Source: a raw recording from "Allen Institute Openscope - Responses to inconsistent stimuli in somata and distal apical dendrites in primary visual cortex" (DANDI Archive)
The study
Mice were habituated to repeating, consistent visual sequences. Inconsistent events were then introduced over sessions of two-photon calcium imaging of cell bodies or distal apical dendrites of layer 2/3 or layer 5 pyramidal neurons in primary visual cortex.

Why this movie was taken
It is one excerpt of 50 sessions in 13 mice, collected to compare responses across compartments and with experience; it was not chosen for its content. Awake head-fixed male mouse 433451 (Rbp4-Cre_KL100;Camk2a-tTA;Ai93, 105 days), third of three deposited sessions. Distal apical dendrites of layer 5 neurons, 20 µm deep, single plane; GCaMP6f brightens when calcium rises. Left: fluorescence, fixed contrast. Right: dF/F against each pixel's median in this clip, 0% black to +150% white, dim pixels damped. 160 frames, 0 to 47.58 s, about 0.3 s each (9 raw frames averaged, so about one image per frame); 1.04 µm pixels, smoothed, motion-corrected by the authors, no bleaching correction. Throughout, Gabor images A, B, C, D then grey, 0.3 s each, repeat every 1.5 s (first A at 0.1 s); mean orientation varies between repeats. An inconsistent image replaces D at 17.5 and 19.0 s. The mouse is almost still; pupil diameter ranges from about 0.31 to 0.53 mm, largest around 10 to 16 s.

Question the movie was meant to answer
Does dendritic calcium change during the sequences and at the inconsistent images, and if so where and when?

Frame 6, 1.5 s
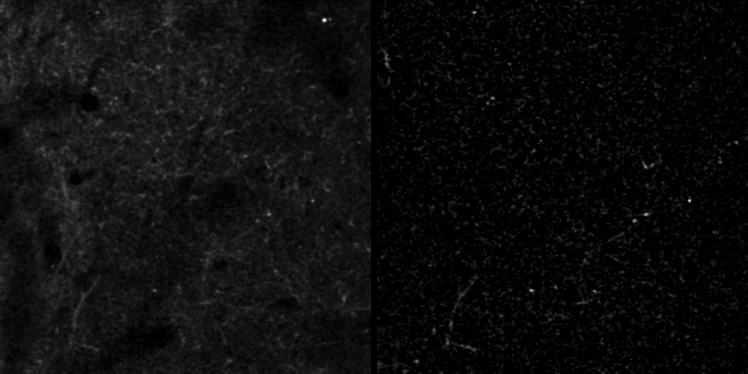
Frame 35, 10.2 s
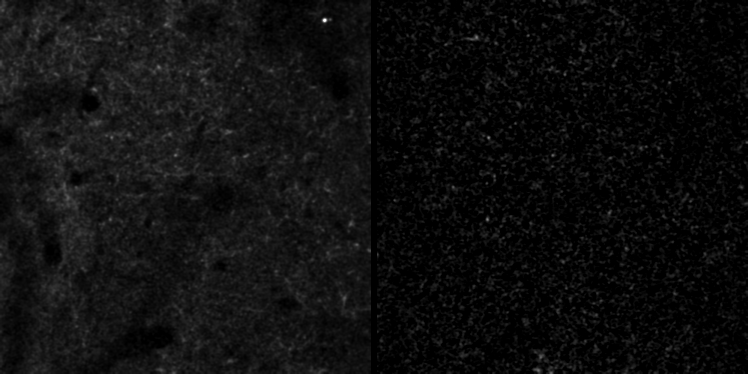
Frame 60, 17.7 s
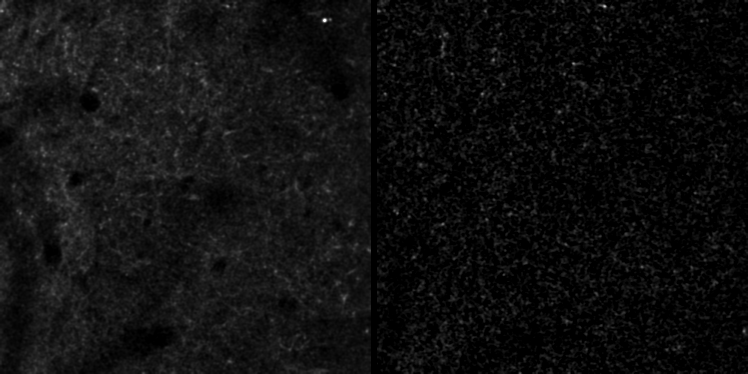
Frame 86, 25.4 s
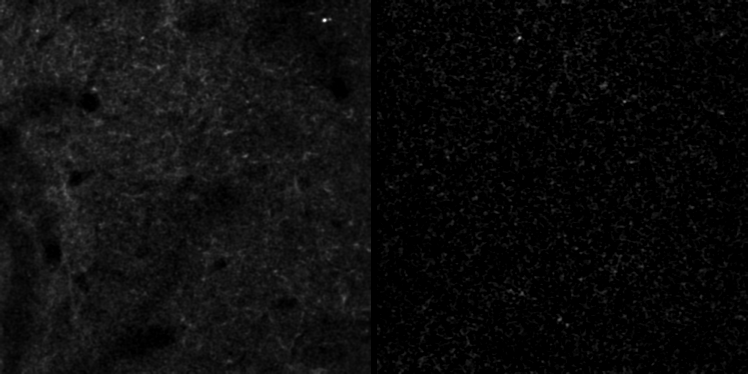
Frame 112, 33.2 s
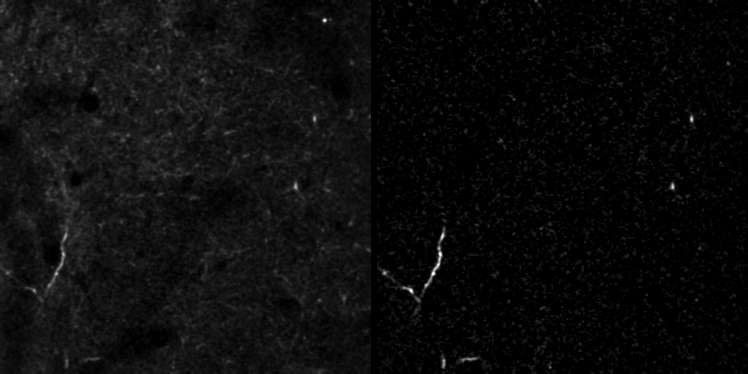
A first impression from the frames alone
The same bent branch is activated in different spatial patterns: the foot is lit in weak events and missing in the strongest one. Seen in frames: at 1.5 and 18.9 s the oblique arm and the short foot beyond the sharp bend are both visible at modest dF/F. At 29.6 s the arm is far brighter, a faint extension runs the other way toward a second arc that is also active, and the foot is not visible. If one event invaded the whole branch, a stronger arm should come with an easily seen foot. Inference: calcium may be confined by the bend or a branch point, as in a local spike or inhibition of one daughter branch, or two different dendrites may overlap along the arm. The notes treat these as repeats of one branch and do not report the difference.

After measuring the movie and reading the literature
Likely two overlapping dendrites, not one bent branch
What looked like one nerve-cell branch lighting up in two different patterns is most likely two thin branches that overlap in the image for part of their length and become active at different times.

No z-stack or reconstruction exists here, so whether one or two dendrites are present can only be inferred. The first reader saw a bent dendrite light up four times, its foot missing in the brightest event, and suggested calcium held back at the bend or a branch point, or two overlapping dendrites.

The missing foot is real: it is at noise in 1 of 4 events in this clip and clear in 3 of 4. It was not hidden by movement, focus or clipping. It is not a feature of weak events only, since frame 151 has about 80% of the strongest arm and a bright foot.

The premise of one branch is doubtful. In the upper arm, 3 of 3 foot events lie on one line and 3 of 3 footless events (1 here, 2 the day before) on another, about 2 µm apart, with non-overlapping 95% noise ranges. Calcium held within one unbranched dendrite should not move that line. Companions switch as well. Two dots and the bend join 3 of 3 foot events and 0 of 3 footless ones; a left-edge segment joins 3 of 3 footless events and 0 of 3 foot events.

Several results go against the simple picture. The lines agree within about half a pixel in the middle, so a shared segment is possible. An apparent second separation near the bend is not secure in this clip, and positions at the extreme upper end are mixed across days. A distant arc that I first counted as a companion is inactive in both footless events of the previous day and fires alone elsewhere. The left-edge pixels are also lit at frames 40-42, in a different shape. The foot-to-arm ratio varies from 1.59 to 0.80 among foot events.

I judge two overlapping dendrites about 88% likely, one dendrite with confined calcium about 7%, and independently active sister branches about 4%. Seen: two lines and two partner sets, in one mouse and one spot, six events. Untested: cell identity and mechanism.

Single-plane projection is exactly what would produce this, because nearby depths merge. Averaging nine raw frames can blend events within 0.3 s but cannot shift a registered line. The excerpt limits the count to 47.6 s per session; session 1 had no such event, though a third dendrite crosses the foot area.

The nearest paper opened, PMC6974354, reports under 3% branch-specific transients in layer 5 tufts and warns of contamination from neighbouring dendrites. The source paper notes that segments often intersect. Nothing new remains beyond one worked example of that caution.

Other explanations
(a) One dendrite, calcium confined by the bend or a branch point. For: foot at noise while the arm is strongest; middle segment shared within about 0.5 px. Against: the upper arm, away from the bend, lies on a different line in 3 of 3 against 3 of 3 events, and separate partners switch too; it would need a forked segment with a different daughter active at each end. About 7%.
(b) Sister branches of one neuron side by side, each active alone. For: not excluded without reconstruction. Against: published L5 tufts in V1 show under 3% branch-specific transients, mostly smallest amplitude (PMC6974354). About 4%.
(c) Motion or focus change. Against: shift 0.2 px or less, normal static correlation. Under 1%.
(d) Noise or clipping hiding the foot. Against: expected ratio 0.8-1.6, measured 0.00±0.05. Under 1%.

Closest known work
PMC6974354 (opened by search terms), the nearest: L5 tufts in awake mouse V1, sibling branches r = 0.92, under 3% branch-specific transients; warns that axons or dendrites of other labelled neurons may give local signals in single dendrites, and excluded overlapping dendrites. Same: area, cell type, pitfall. Differs: sparse labelling with reconstruction. Left as new: nothing beyond one worked example in dense labelling.
PMC10192216 (opened): source paper; general statement that segments intersect.
PMC10860604 (opened): analysis paper; no such example in passages read.
PMC8979587 (not opened; abstract): branch-specific failure of back-propagating calcium influx in L2/3; relevant to rival (a).

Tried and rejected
Motion, clipping and noise as cause of the missing foot: rejected. 'Centrelines cross and reverse sign' (first reading of): withdrawn as a claim for this clip, because noise ranges overlap at 50-56 px. 'Arc is part of B': withdrawn; it is absent in 2 of 2 session-2 events, and the same arc shape fires alone at main frame 126 and session-2 frames 15 and 42 (r 0.77, 0.75, 0.62). Left-edge pixels also light at main frames 40-42 without B, with a different local shape (r 0.21-0.24 with frame 100, against 0.72-0.84 in B events), so another process shares that spot. The mid-arm ROI cannot separate A from B (49 of 60 pixels shared). Upper-end positions at 4-12 px are mixed: session-2 frame 96 lies at 0.5-1.2, with frame 151 (0.5-0.8) and not with frame 100 (-0.5-0.2); cross-day alignment is one translation only. Correlations outside the arm are low (0.26 or less). Not run: bimodality over the full session, raw-rate timing, z-stack.

